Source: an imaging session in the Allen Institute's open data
# A motor cortex neuron that earned water but could not stop

For twelve minutes, one neuron in a mouse's motor cortex controlled the animal's access to water. It succeeded on the first 52 trials in a row, which looks like precise control of a single cell. Yet the neuron had produced nearly full-sized bursts before it was ever connected to the reward. It burst along with a few dozen other cells, and it kept bursting after the water came, even though this held up the next trial, once for 46 seconds.

My reading is that the mouse did not learn to operate one cell. It drew on a burst that its cortex could already make, probably tied to a movement, and came to launch it at the start of each trial. The burst took about ten trials to become strong and reliable. Stopping it remained a problem for most of the session.

## The circuit and the task

Layer 2/3 of primary motor cortex is a network of interconnected excitatory cells that combines sensory and frontal input and passes it to the deeper output layers. A brain-computer interface lets an experimenter choose which of these cells matters. In published work with this task, mice raised the activity of the chosen cell, the conditioned neuron, over tens of trials, while most surrounding cells changed little (Daie and colleagues, 2026, bioRxiv preprint).

This mouse was a five-month-old female, head-fixed in a tube, in what the log calls her first session. Her excitatory neurons carried the calcium indicator jGCaMP8s. One plane, 150 micrometres deep, was imaged 58 times a second. It held 278 cells, of which 91 gave signals well above the noise. Activity is given here as the percentage by which a cell's fluorescence exceeded its resting level.

Each trial began with the withdrawal of a water port and, 0.18 seconds later, a tone, so a response to the tone may be a response to either. Whenever the conditioned neuron was above a threshold, the port stepped back towards the mouth, faster for greater activity and with a delay of about half a second. The threshold lay so close to rest that noise alone could bring the port in slowly. If the port arrived within ten seconds, a lick released water. The port then stayed in reach, and the next trial could not start until the neuron had fallen below threshold again.

The mouse earned water on 55 of 59 trials. Three times the experimenter reduced the gain, the port speed bought by a given amount of activity, to 55%, 30% and finally 23% of its starting value. Everything measured below comes from this one session.

## 1. The large bursts came before the conditioning

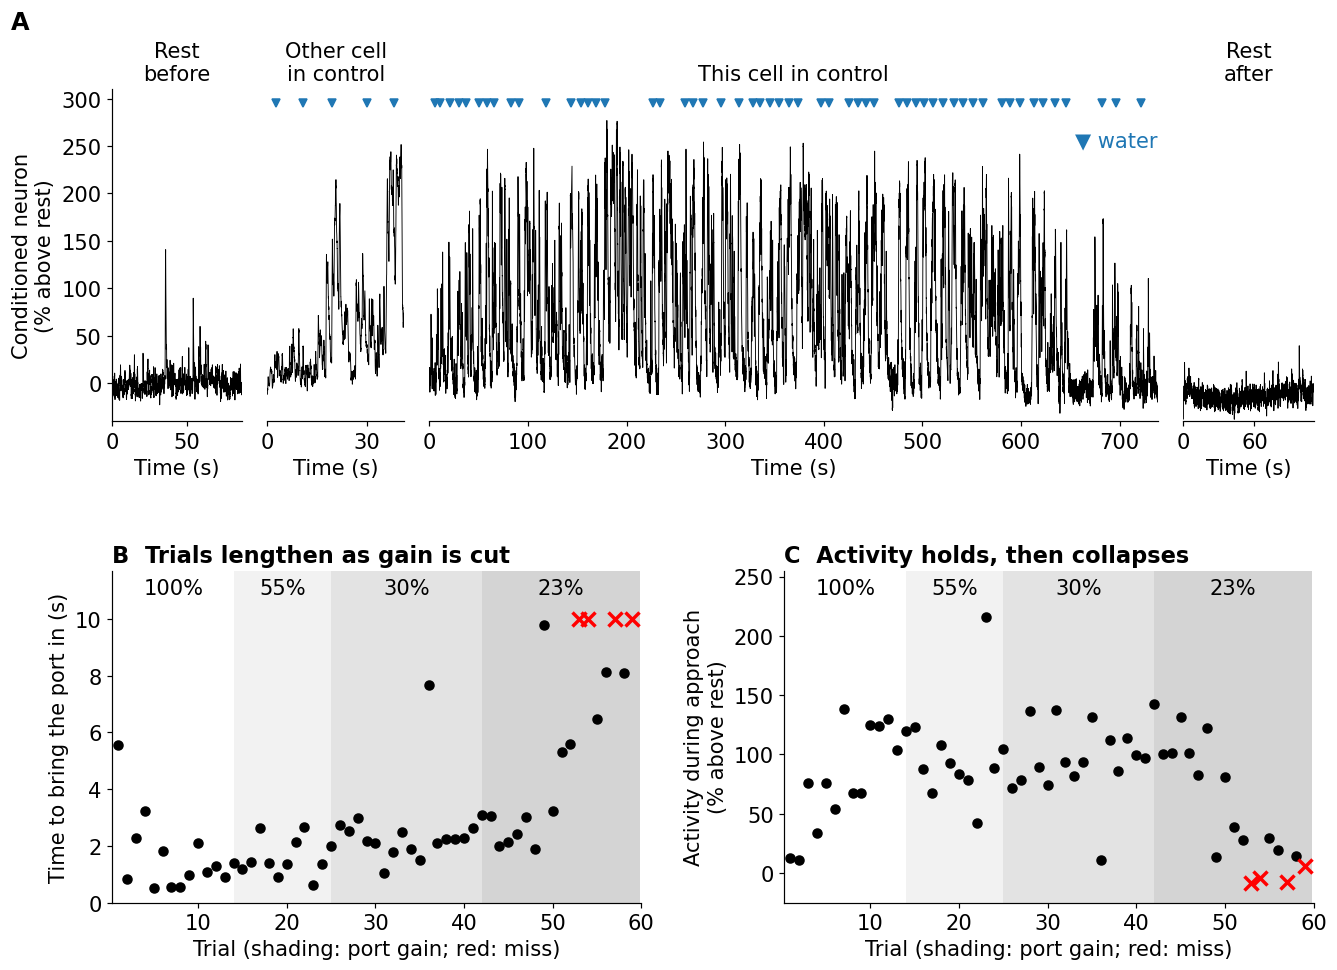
At rest the conditioned neuron was nearly silent. It spent 1% of the time more than 50% above its resting level. From trial 5 to trial 48 it spent 61% of the time there, and in the rest period afterwards it never got there. Its mean activity while the port approached rose from 34% on the first four trials to 100% on the next eight, though a differently drawn outline of the cell puts the rise nearer twofold.

On its own, that rise would pass for rapid learning. But four minutes earlier, before a brief false start with this neuron, the experimenter had tried a different cell for five trials. That cell barely stirred, and the port crept in on noise. The future conditioned neuron, which controlled nothing, peaked on those trials at 31%, 51%, 206%, 128% and 243% (panel A). The largest peak it ever reached while in control was 272%. It therefore went from near silence to almost its full range in 40 seconds without any influence over the port.

Once in control, it did stand out. Over the first 40 trials, only about 2% of the other cells increased their pre-reward activity more steeply, which fits the published result. But it had also been the most active monitored cell in the earlier run, and may have been chosen for that reason. The published study deliberately chose cells that responded weakly at the start of a trial.

The probable explanation is that working for water brings on a motor state that drives this cell hard. Conditioning may still have shaped the company it kept. Its pattern of correlations with 47 other monitored sites in the earlier run only loosely resembled the later one (rank correlation 0.35). But the capacity for large bursts did not have to be built.

## 2. A group of cells switches on at the tone and stays on until water arrives

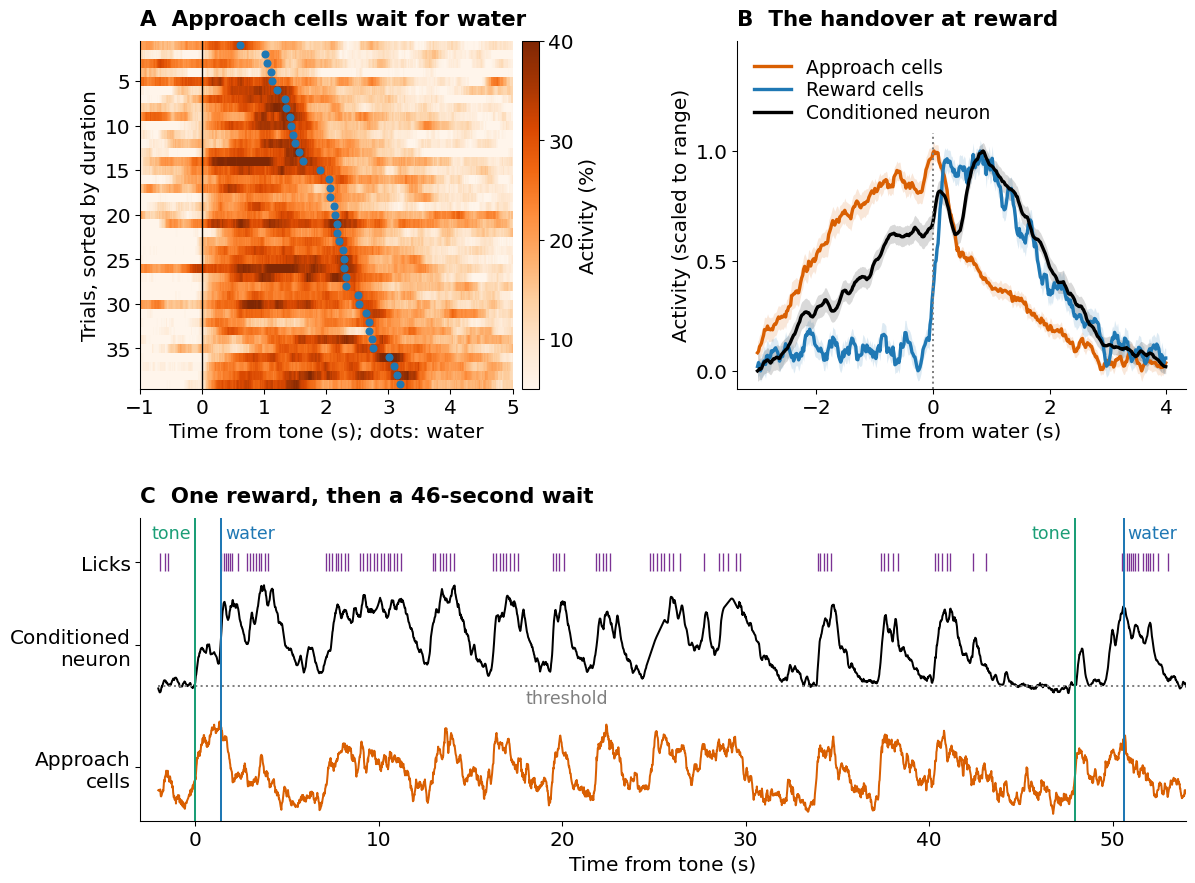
The tone set off a broad wave. The neuropil, the mesh of axons and dendrites between cell bodies, was halfway to its peak within a tenth of a second. Besides the conditioned neuron, 34 cells (12%) rose by more than this background could explain. Call them approach cells. The count is conservative, since a milder allowance for background gives about 100. The responses were repeatable: of 28 cells picked on half the trials, 26 also rose on the other half.

Approach cells did not give a pulse of fixed length. On trials lasting up to about three seconds, they stayed on for as long as the port took to come (panel A). Each extra second of waiting prolonged their activity by 1.05 seconds (correlation 0.75 over 39 trials), and their signal fell to half a median of 0.56 seconds after the water. Part of that lag is the decay of the indicator. On the few much slower trials, their activity usually started late or came and went.

At the water, the approach cells gave a last brief peak and another 22 cells switched on. The two groups were almost separate. Only two cells rose at the tone and then clearly rose further after the water, and one was the conditioned neuron (panel B). It peaked 0.86 seconds after the reward, and on 35 of 44 trials it was more active in the second after the water than in the second that earned it.

The approach cells showed no special bond at rest. The 17 best resolved had a mean pairwise correlation of 0.18 during the task, but 0.04 before and 0.02 after, no more than other active cells. This fits a shared input that binds them during an action. It does not exclude strong connections among them, because they were much quieter at rest and each rest period lasted under two minutes.

## 3. When the task got harder, the circuit paid in time

Cutting the gain more than fourfold could have pushed the neuron to fire harder. It hardly did (first figure, panels B and C). Through trial 48, and leaving aside the first four trials, its mean activity during the approach was 100%, 98%, 95% and 107% at the four settings. The median time to bring in the port grew from 1.0 seconds to 1.4, and then to about 2.3 at the two lowest gains. At the lowest gain this lasted only about seven trials, however. Over the remaining eleven, activity averaged 19%.

The cell's resting fluorescence also dimmed by about 14% over the session. Measured against that sinking baseline, its activity on the good trials at the lowest gain was 139%, so some late increase is possible. The indicator may also compress the largest bursts. Either way, the signal that reached the port stayed nearly flat until the collapse.

A circuit that stays on until water arrives needs no new learning to cope with lower gain. The same burst simply runs longer. With ten seconds allowed and fewer than three usually needed, there was also little pressure to do anything else.

## 4. The bursts return with licking and block the next trial

Only activity around the time of the port's approach could earn water. In the first 48 trials, the windows from tone to arrival took up 16% of the time and held 17% of the conditioned neuron's above-threshold activity. The cell rose dependably at the tone, but on average it was about as active when activity was useless as when it paid.

The surplus had a cost. After most rewards the next tone came in about 6.5 seconds. After 13 of these 48 rewards it took more than ten, because the neuron would not stay quiet. Those 13 waits filled 270 seconds, 45% of the first ten minutes and about three minutes more than ordinary waits would have taken. The published study found that the interval between trials lengthened by about a second on average as mice learned. Here the same side effect was far larger.

The long waits had a clear structure (second figure, panel C). The mouse returned to the port in bouts of licking about three seconds apart, making a median of 47 licks against 14 in ordinary waits. Across 53 bouts that brought no new water, the conditioned neuron rose by an average of 57 percentage points. Randomly shifted timings rarely gave more than 16.

These bouts recruited both groups, but favoured the approach cells. Eighteen of the 34 responded significantly, against roughly a quarter of the reward cells, and their mean rise was at least twice as large. So approach cells do not need the tone or a moving port. Nor are they simple lick cells, because they declined while the mouse drank.

My guess is that they accompany an effort to get at the port, involving the jaw, forelimbs or posture. Movement-related activity is widespread in the mouse brain and strongest in motor regions (Wang and colleagues, 2025, Nature Neuroscience). Only tongue contacts were available here, so the movement cannot be named. If the guess is right, the mouse was caught in a loop: trying for water excited the very neuron that had to fall silent before more was offered.

## 5. The cast changes while the output holds steady

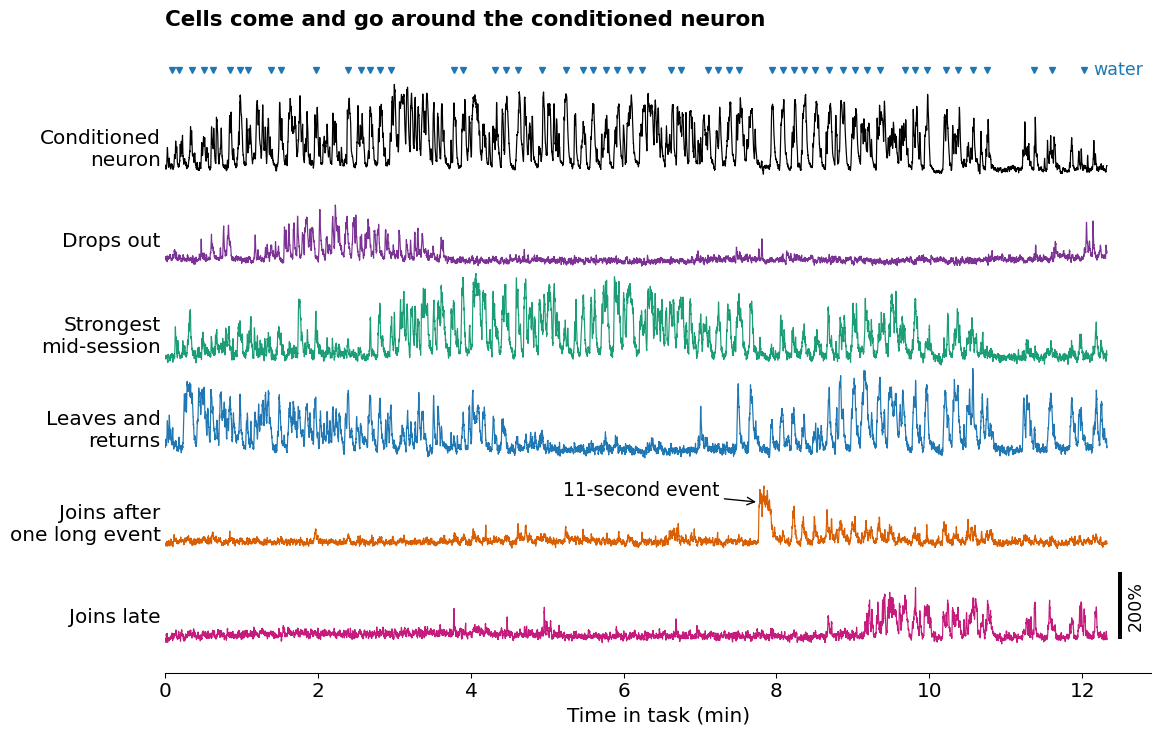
From trial 9 to trial 48 the conditioned neuron's activity just before reward showed no lasting shift. Among the other 90 well-resolved cells, 13 did shift, seven upwards and six downwards. In 11 of them a single step fitted better than a steady ramp, though often narrowly. The steps were scattered from about trial 13 to trial 45, with no single moment of reorganisation.

Some changes were large. One cell gave a mean response of 7% on trials 9 to 43, then 64% on trials 45 to 48, and stayed active to the end. Another burst strongly for four minutes, nearly vanished for more than two, and came back at least as strong. The population pattern as a whole changed moderately. Its correlation was 0.74 between nearby trials and 0.59 between trials at least 20 apart.

A shift in focus is an unlikely cause of the large switches, since the resting brightness of these two cells varied by only about a tenth. The neuropil pattern also changed, however, so some of the gradual change may come from inputs or optics.

One case hints at fast plasticity. A weakly responsive cell produced a single event lasting 11 seconds. It skipped the next trial, then responded at 51% for eight trials, compared with 12% before, and then faded. In the hippocampus, rare large calcium events can create new responses in one shot (Dorian and colleagues, 2026, Nature Communications).

Here that remains a guess. Of 39 stretches of activity longer than six seconds, in 17 cells, only 23 were followed by stronger responses, and long events tend to occur when a cell is already entering an active phase. A second cell also had a long event at the same moment as the 11-second one, while the conditioned neuron fell silent, which suggests that the mouse briefly did something different. Changes of posture could explain the turnover as well as changes at synapses. In either case the task constrained only one cell and left the others free to vary.

## 6. Large events are rare in most cells, and a few cells avoid the approach

Behind the bursts, strong activity was sparse. Only calcium events of roughly 50% or more stood clear of the noise, and the median cell produced 0.3 of these a minute. A quarter of the cells produced none, but they were not silent: a slightly looser criterion finds events in all but 3% of cells. A typical event lasted 0.9 seconds, and only one in a hundred lasted more than six. The most active tenth of the cells supplied 81% of all event activity, counting both size and duration.

The task did not raise the overall number of events. The mean was 1.5 per cell per minute at rest beforehand, 1.2 during the task and 1.1 afterwards. Long bursts count as single events and isolated spikes are probably missed, so these are not firing rates.

Suppression can be seen only in cells that are otherwise active. Of 59 with enough events to judge, eight started fewer than expected between the tone and the reward, where chance would give about two such cells. The clearest produced 54 events and none in that window, against ten expected. Twenty-two cells seemed to dim at the tone once background was subtracted, but hardly any dimmed in their raw fluorescence, so most of that apparent suppression is doubtful. Local inhibition recruited by the approach cells could silence the real cases. They might equally prefer something the mouse did only between attempts. Inhibitory cells were not imaged.

## 7. The tone gains control of the circuit, then loses it

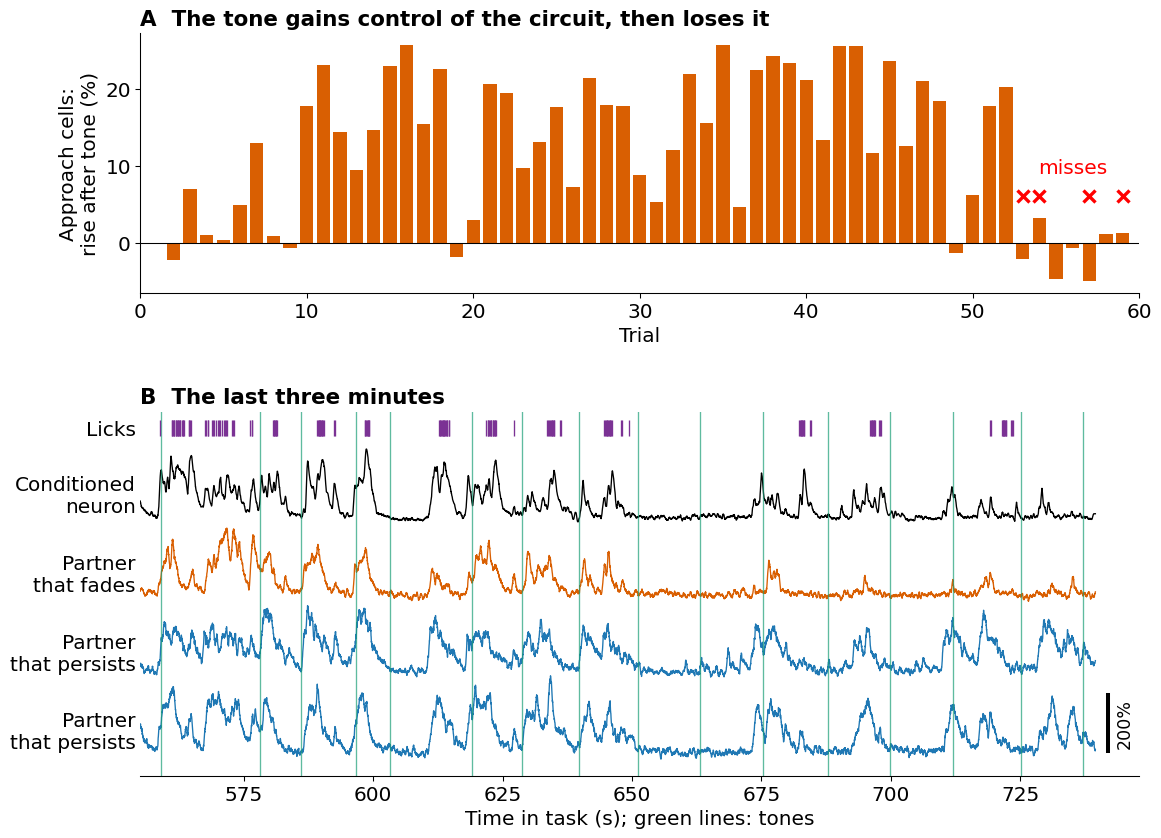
The approach cells answered the early tones weakly. Their mean rise grew from 3 points on trials 2 to 9 to 17 points on trials 10 to 48, when it exceeded five points on 36 of 39 trials (panel A). Three early trials were won in half a second, by activity already under way at the tone. From about 90 seconds into the task, the tone usually launched the burst. The burst itself also grew, from 17% to 29% just before water, so more than its timing changed. Learning or growing engagement could each produce this.

After a lapse on trial 49, the link failed altogether on trial 53. Of the last seven tones, two found the approach cells already active and five failed to rouse them. All four misses fell in these trials. The average over all cells showed the same gain and loss, so the pattern does not depend on which cells were picked.

The circuit could still burst, but it did so at its own times and filled 21% of the time instead of 41%. The bursts also changed in composition (panel B). Within them the conditioned neuron fell by half, even allowing for its dimmer baseline, a drop that less licking explains only in part. One partner fell by about 70%, while two others kept most or all of their strength. The median brightness of cells stayed within 1%, which argues against a general loss of signal, though one cell in six changed by more than a tenth, so the focus may have drifted.

The mouse probably disengaged. Two of the last three rewards were collected 0.6 and 1.4 seconds after the port arrived, whereas the first 48 were all taken within 0.3 seconds. Waning thirst, fatigue and discouragement at the lowest gain cannot be told apart. Licks in the three seconds after water fell from 14 on the first ten rewards to 9 on the last ten, but they were already down to 10 on trials 23 to 48, while the circuit was answering well. The neuron's dimming also made the fixed threshold harder to reach, though that cannot explain why the other cells stopped answering the tone.

## What this session suggests

This patch of layer 2/3 behaved like part of a circuit for sustaining an attempt. It came on with a cue or with the mouse's own licking, held until water arrived, and then handed over to other cells. The conditioned neuron was an effective controller because it took a large part in that activity. It was an inefficient one because it also fired during drinking and during fruitless retries.

None of this rules out the local synaptic changes reported for this task, or some selective strengthening of this neuron, and connections were not assessed here. It does show that a run of 52 successes and a two- to threefold rise in a neuron's activity need not mean control over that neuron alone. What changed most clearly was that the start of a trial came to launch a strong, shared burst.

